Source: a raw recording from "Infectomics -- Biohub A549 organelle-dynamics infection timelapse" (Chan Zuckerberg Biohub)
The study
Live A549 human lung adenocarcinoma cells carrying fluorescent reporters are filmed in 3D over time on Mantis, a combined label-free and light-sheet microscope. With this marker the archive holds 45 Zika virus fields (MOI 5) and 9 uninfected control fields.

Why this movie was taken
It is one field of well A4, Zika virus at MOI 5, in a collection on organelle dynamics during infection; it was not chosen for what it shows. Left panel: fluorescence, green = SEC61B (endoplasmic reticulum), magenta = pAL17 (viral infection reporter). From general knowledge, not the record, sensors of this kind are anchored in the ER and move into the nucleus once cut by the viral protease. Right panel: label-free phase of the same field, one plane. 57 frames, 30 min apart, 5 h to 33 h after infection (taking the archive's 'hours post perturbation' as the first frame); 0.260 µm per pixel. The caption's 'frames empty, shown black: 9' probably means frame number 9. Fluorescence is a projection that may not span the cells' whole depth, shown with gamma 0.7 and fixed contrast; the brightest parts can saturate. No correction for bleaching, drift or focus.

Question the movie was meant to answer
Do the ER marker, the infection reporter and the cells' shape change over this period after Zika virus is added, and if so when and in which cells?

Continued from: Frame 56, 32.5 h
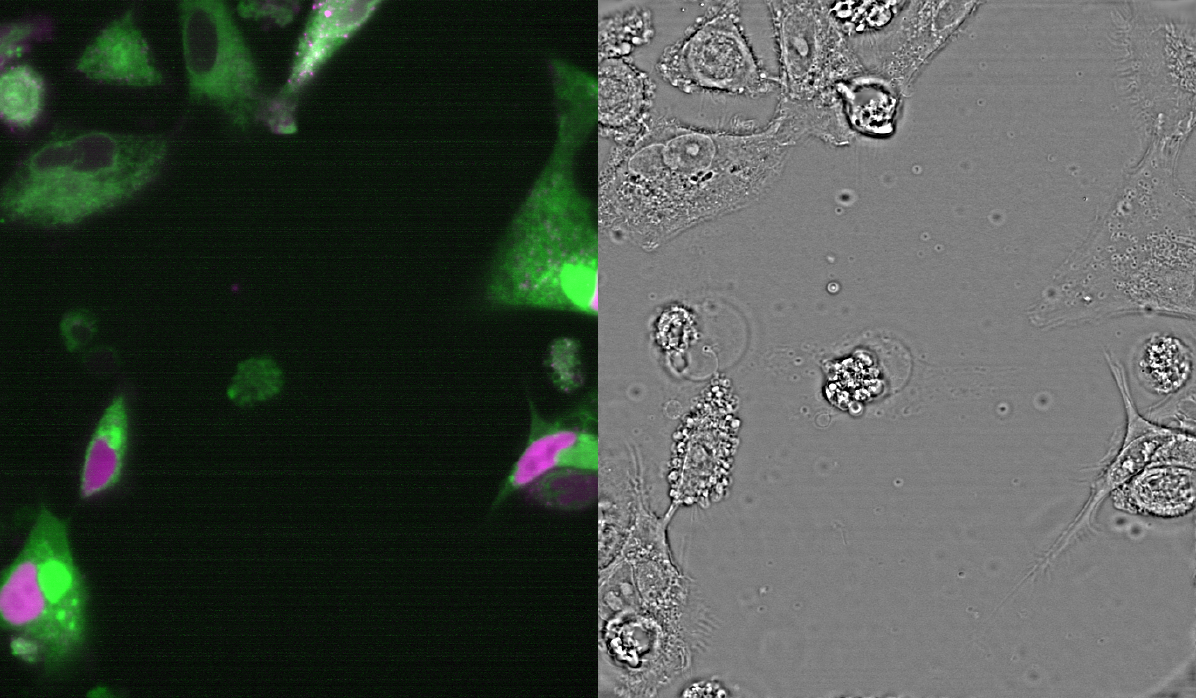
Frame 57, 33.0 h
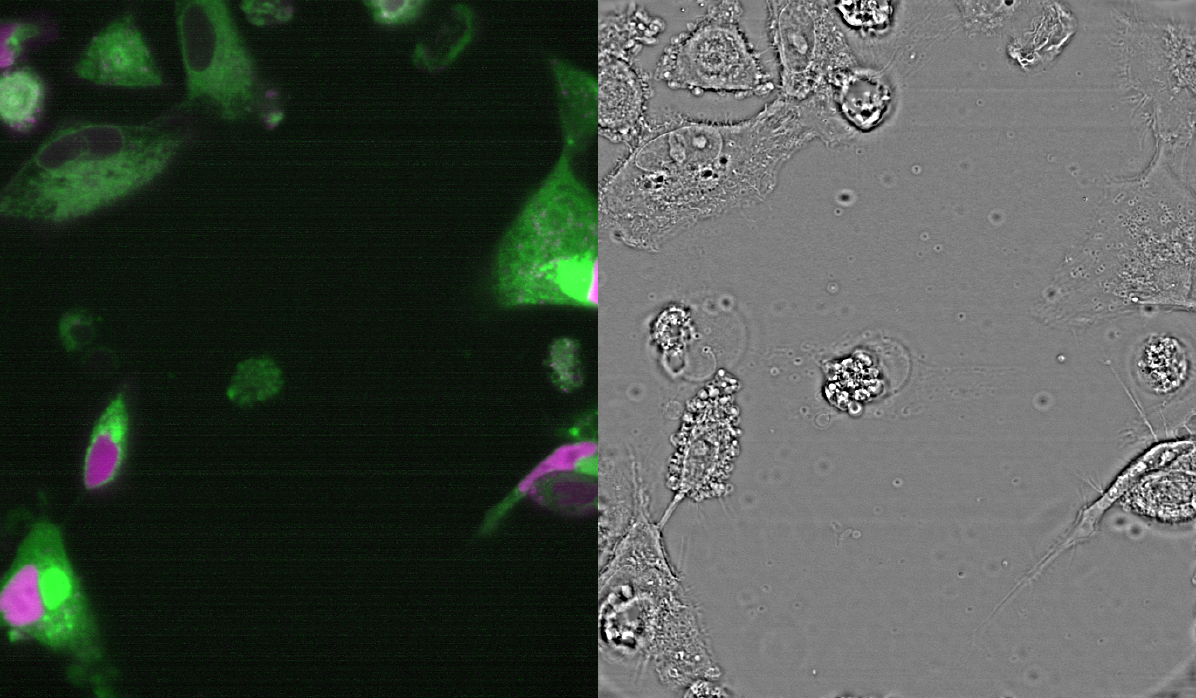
By the last frame, the cells with bright nuclear pAL17 have two outcomes, collapse or continued motility with a large SEC61B mass. The spindle cell that came from the bottom edge pulls toward the right edge while keeping its long process. Its nucleus narrows into a wedge and bright pAL17 extends into the process base, probably through traction, though some reporter may be cytoplasmic. The right-edge cell narrows its link to the SEC61B-filled neighbour above, and its mass becomes wedge-shaped with small bodies alongside, so the mass deforms with the cell.

The top spindle cell withdraws within half an hour, leaving a fragment by the refractile body. A rounded SEC61B body and a curled cell appear nearby, their origin unseen, so its survival is uncertain. The bilobed sister keeps its pAL17-filled nucleus despite blebbing, which argues against completed death.

The dim-nucleus cells remain reticular to 33 h. The order here, cell-specific pAL17 rises from about 8 h, then SEC61B masses from about 13 to 16 h, then many collapses, fits infection. Uninfected fields start with similar nuclear pAL17 but dim instead and form no such masses, while other infected wells repeat both changes. Which cells are infected is still inferred, since no viral product is stained.

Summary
A549 cells use the ER for membrane-protein synthesis; in other work, Zika translates and replicates its genome on this membrane. At 5 h, SEC61B forms a network and nuclear rim, while pAL17 already marks several nuclei, as in uninfected cells. Cells keep crawling, and divisions finish by 6.5 h, probably 8 h, and 16 h, so cycling continues after virus addition. From about 8 h, pAL17 rises in the central, left, left-edge and lower spindle nuclei. SEC61B bodies appear in the left cell at 11–12.5 h, clear around its division, then return in one daughter. From about 13 h the left-edge cells gather SEC61B against their nuclei, in a compact mass by 16 h, and by 20.5 h several pAL17-bright cells hold dense masses against deformed nuclei. Cells collapse abruptly at 14.5 h, 19.5 h, probably 21.5 h, 25–25.5 h, 27.5 h and 30–31.5 h. Blebbing, shrinkage and nuclear pAL17 loss suggest apoptosis, with later ballooning suggesting secondary lysis. Other mass-bearing cells still move at 33 h, while dim-nucleus neighbours stay spread and reticular.

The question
All three change, in particular cells, and comparison with other wells favours infection as the cause without proving it cell by cell. Central nuclear pAL17 is flat to 6.5 h, climbs from 7.5–8 h and levels off near 1.6 times baseline by 10 h. Between 16.5 and 22 h the brightest nuclei here are about three times brighter than the brightest in three uninfected fields, where nuclear pAL17 only falls. The formerly binucleate-looking pair falls in the same way. Juxtanuclear SEC61B masses are clear from about 16 h and in survivors at 33 h; two other infected wells show bright nuclei and masses, and the uninfected fields show no such masses. Shape changes early through motility and division; collapse is seen from 14.5 h and is most frequent after 25 h, while uninfected fields fill with cells and lose few. The central cell collapsed without an evident mass, so masses are not a required step. The uninfected fields all come from one well, no viral product is stained, and SEC61B aggregation or light stress could contribute.

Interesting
First, the SEC61B bodies clear around mitosis and return in one daughter. That daughter dies by 25.5 h; its sister keeps a pAL17-filled nucleus to 33 h. Mitosis may dissolve these assemblies, with siblings inheriting different viral loads. The sequence is fairly secure, its cause is not. Tracking more divisions, then staining dsRNA and NS3, would test it.

Second, the dim-nucleus pair loses more than half of its early nuclear signal by 16 h and most of its pAL17 puncta by 20.5 h. Uninfected nuclei also dim, so this is not a viral effect; turnover of pre-cut reporter, falling expression or bleaching could explain it. It also means that true viral rises start from a sinking baseline. Varied light exposure and an uncleavable reporter would separate the causes.

Third, the newcomer rounds at about 16 h and re-spreads from 22 h without dividing, its nuclear pAL17 still faint. Mitotic slippage is possible but uncertain, since rounding alone is not mitosis. A chromatin marker, with and without virus, would settle it.

